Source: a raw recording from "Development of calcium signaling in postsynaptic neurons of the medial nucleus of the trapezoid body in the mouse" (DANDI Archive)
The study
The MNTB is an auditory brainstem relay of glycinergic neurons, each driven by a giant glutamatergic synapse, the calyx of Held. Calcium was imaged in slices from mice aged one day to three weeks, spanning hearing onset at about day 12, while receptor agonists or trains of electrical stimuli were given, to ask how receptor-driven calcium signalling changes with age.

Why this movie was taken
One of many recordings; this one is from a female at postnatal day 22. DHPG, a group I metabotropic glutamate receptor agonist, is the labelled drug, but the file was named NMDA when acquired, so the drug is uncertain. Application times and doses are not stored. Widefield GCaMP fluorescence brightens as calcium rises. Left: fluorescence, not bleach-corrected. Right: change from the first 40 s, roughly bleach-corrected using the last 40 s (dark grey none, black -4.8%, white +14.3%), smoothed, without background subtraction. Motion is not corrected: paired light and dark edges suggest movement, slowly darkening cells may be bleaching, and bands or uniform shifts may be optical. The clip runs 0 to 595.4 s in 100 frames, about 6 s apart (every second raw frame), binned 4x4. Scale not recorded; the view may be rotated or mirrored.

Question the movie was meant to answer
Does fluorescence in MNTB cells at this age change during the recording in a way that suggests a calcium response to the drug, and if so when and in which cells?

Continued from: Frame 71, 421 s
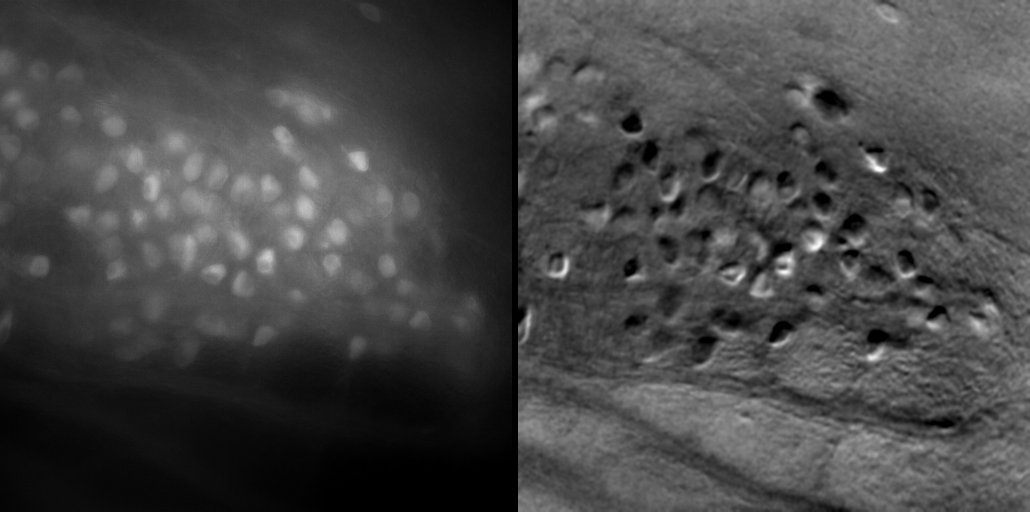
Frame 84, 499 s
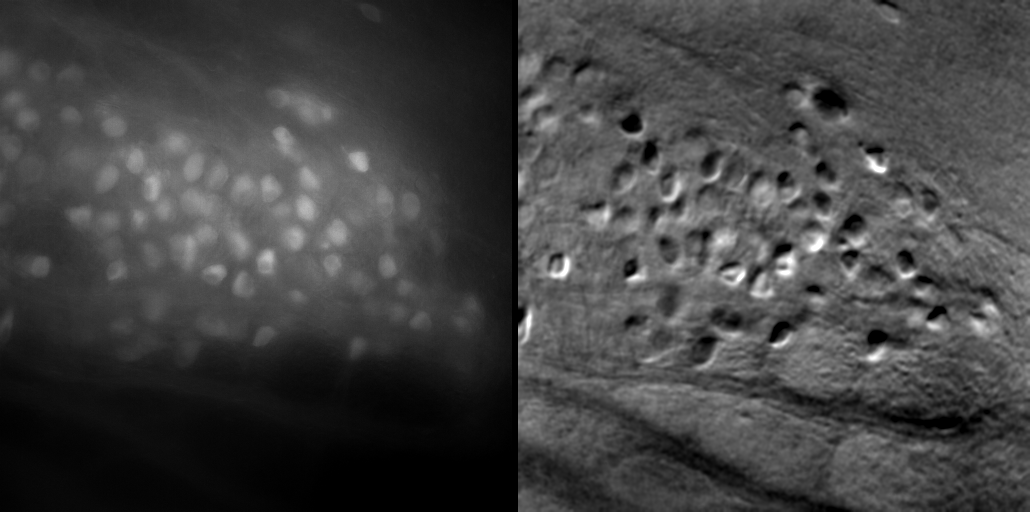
The MNTB neurons settle into a quiet late phase: no soma switches on between 421 and 499 s, and the last traces of the staggered rises fade. The cell beside the bright upper cluster loses most of its weak remnant, leaving mainly edges, as expected if pumps and exchangers have restored low calcium after firing or store release stopped. Whether agonist washout, receptor desensitization or the end of spontaneous activity caused this is unknown.

The soma beside the star-shaped structure stays bright, with a dark cap becoming clearer opposite its brightest side as the tissue creeps on. Displacement makes the cap, but followed as it moves the soma still fades less than neighbours that never rose. Its persistence could mean calcium still partly raised, slower bleaching or a lasting focus difference. Other paired rims and uniformly dark somata hardly change, fitting a lasting shift plus bleaching better than active signalling.

The tissue outside the nucleus dims by 457 s while the nucleus looks lighter, but this spans cells and neuropil alike, so it is optical. The dark patch beside the star-shaped structure remains a cap on the displaced soma and does not report the structure's calcium.

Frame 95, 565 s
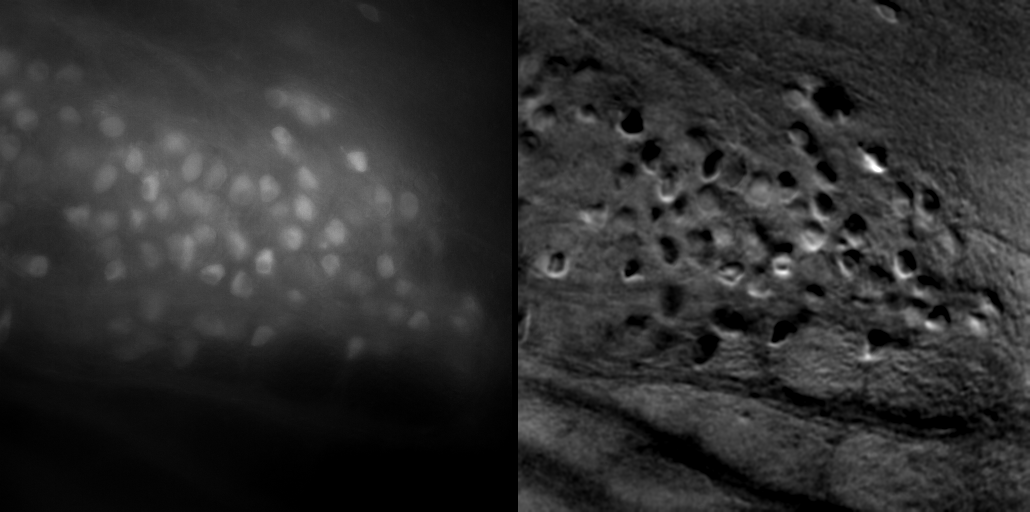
The MNTB neurons remain quiet: no soma switches on between 499 and 565 s. Instead, the tissue shifts again, sideways, from about 505 s and mostly by 541 s, when many somata gain larger dark caps and several bright ones shrink together. A soma near the nucleus's lower margin goes from bright across its body to a thin rim by about 541 s, and a central one fades. Pumps and exchangers could be clearing calcium there, but somata that rose near 200 s and somata that never rose lose brightness by the same proportion, about an eighth, in their interiors and edges alike. A shared loss of signal, with displacement, therefore fits better than calcium clearance in the responding cells.

One rounded soma in the upper central nucleus stays lighter across its whole body, but it has shown no rise of its own; it fades more slowly than its neighbours, so slower bleaching fits better than sustained calcium.

A dark strip sharpens between central somata from 523 s. It appears with the shift and lies largely outside the star-shaped structure's original outline, so it is probably displacement and not that structure. The dimming of the tissue outside the nucleus is probably mostly optical, so the darker somata need not mean lower calcium.

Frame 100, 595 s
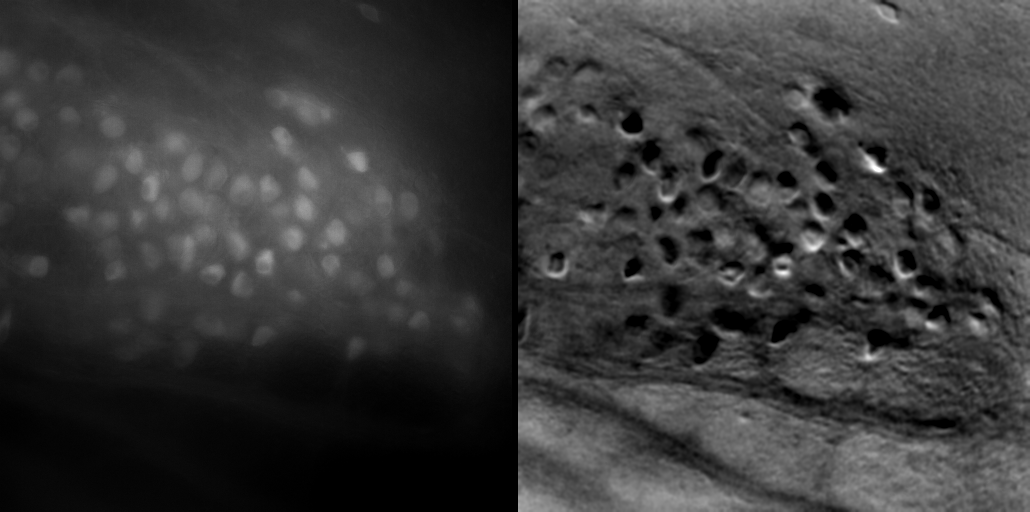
The MNTB neurons end the recording quiet: no soma switches calcium on or off between 565 and 595 s, and the rims, dark caps and dark somata keep their shapes. The rounded upper central soma stays only slightly lighter, as slower bleaching would leave it. The tissue outside the nucleus brightens, dims and brightens again between samples, so much of its dimming at 565 s was part of this optical fluctuation.

Across the movie, two sets of events suggest calcium signalling. Roughly a third of the measurable somata rose between about 186 and 223 s, as whole cell bodies, and then sagged slowly; sideways displacement does not account for this, though a focus change in the deforming tissue could contribute. A few somata then rose separately between about 283 and 325 s and mostly faded by 421 s, probably through store release or firing followed by pump and exchanger clearance. The first is the better candidate for a drug response because many cells shared it, but its cause is open without drug timing. Most somata stayed silent, which would fit weak agonist-driven signalling at P22, and bleach correction to these last 40 s could hide a shared rise lasting to the end.

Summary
Each MNTB principal neuron is driven by one calyx of Held. Calcium can enter through NMDA receptors and voltage-gated channels, or leave stores through mGluR–Gq–IP3 signalling; pumps and exchangers then clear it. The neurons rested through the first minutes, while a star-shaped structure between central somata, perhaps an astrocyte, went from about 6% above its surroundings at 0 s to below baseline by 24–42 s, and lost its dark outline again between about 210 and 271 s. The slice shifted at 114–138 s without raising any soma. Between about 186 and 223 s, 26 of 68 measurable somata brightened as whole cell bodies, most by 5–40% of their brightness above surrounding tissue, then sagged slowly and unevenly. The tissue began a slow creep at the same time, so a focus contribution remains possible, but sideways displacement does not explain the rise. Between about 283 and 325 s, four somata brightened separately; most had faded by 421 s. The nucleus then stayed quiet, apart from a further shift from 505 s. Fluorescence fell by nearly a third, probably mainly through bleaching.

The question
Partly yes. About a third of the measurable somata, many around the star-shaped structure, others toward the tapering end and in the opposite half of the nucleus, rose together within about 40 s near 200 s, as seen at 235 and 253 s. This is the best candidate for a drug response: it spares other cells, scales interiors and edges alike, and did not accompany the earlier shift. Later rises at about 283–325 s, in somata beside and below the bright upper-border cluster, on the flank nearer the tapering end and in the far upper part, are clearer as single-cell calcium events but too scattered to tie to a drug. The movie does not show that the drug caused either. There was no nucleus-wide rise, whereas fluorescence over the bright tissue rose by about 10% in two P7 DHPG recordings of this dataset, which fits weaker signalling at P22. Drug identity and timing are unknown, and bleach correction could hide a shared rise that lasts to the end.

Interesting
1. The star-shaped structure's early fall, clear at 66 s, could be an astrocyte clearing calcium after spontaneous activity. Low to moderate confidence: its arms fit and the tissue was nearly still, but refocusing could mimic it. Its fading outline near 210–271 s could be recovery, or light from risen neighbours. An astrocyte marker, z-stacks and longer drug-free baselines would test this.

2. The rise near 200 s in only some neurons, then separate rises at about 283–325 s, could mean that a minority keep agonist-sensitive calcium signalling at P22, with store release or firing in bouts added later. Moderate confidence in calcium, low in mechanism. Timed agonist with a calcium-insensitive label and focus tracking, then tetrodotoxin, NMDA or mGluR5/mGluR1 blockers, or store depletion, would separate these routes.

3. The creep and folds that start near 200 s and grow to about a tenth of a soma's width by 505 s, more at the tapering end than in the opposite half, could reflect tissue swelling, for instance from agonist-driven ion and water entry. Low confidence: bath flow or settling could do the same, though uneven movement argues against simple stage drift. Tracking soma positions and volumes, with vehicle controls, would test this.

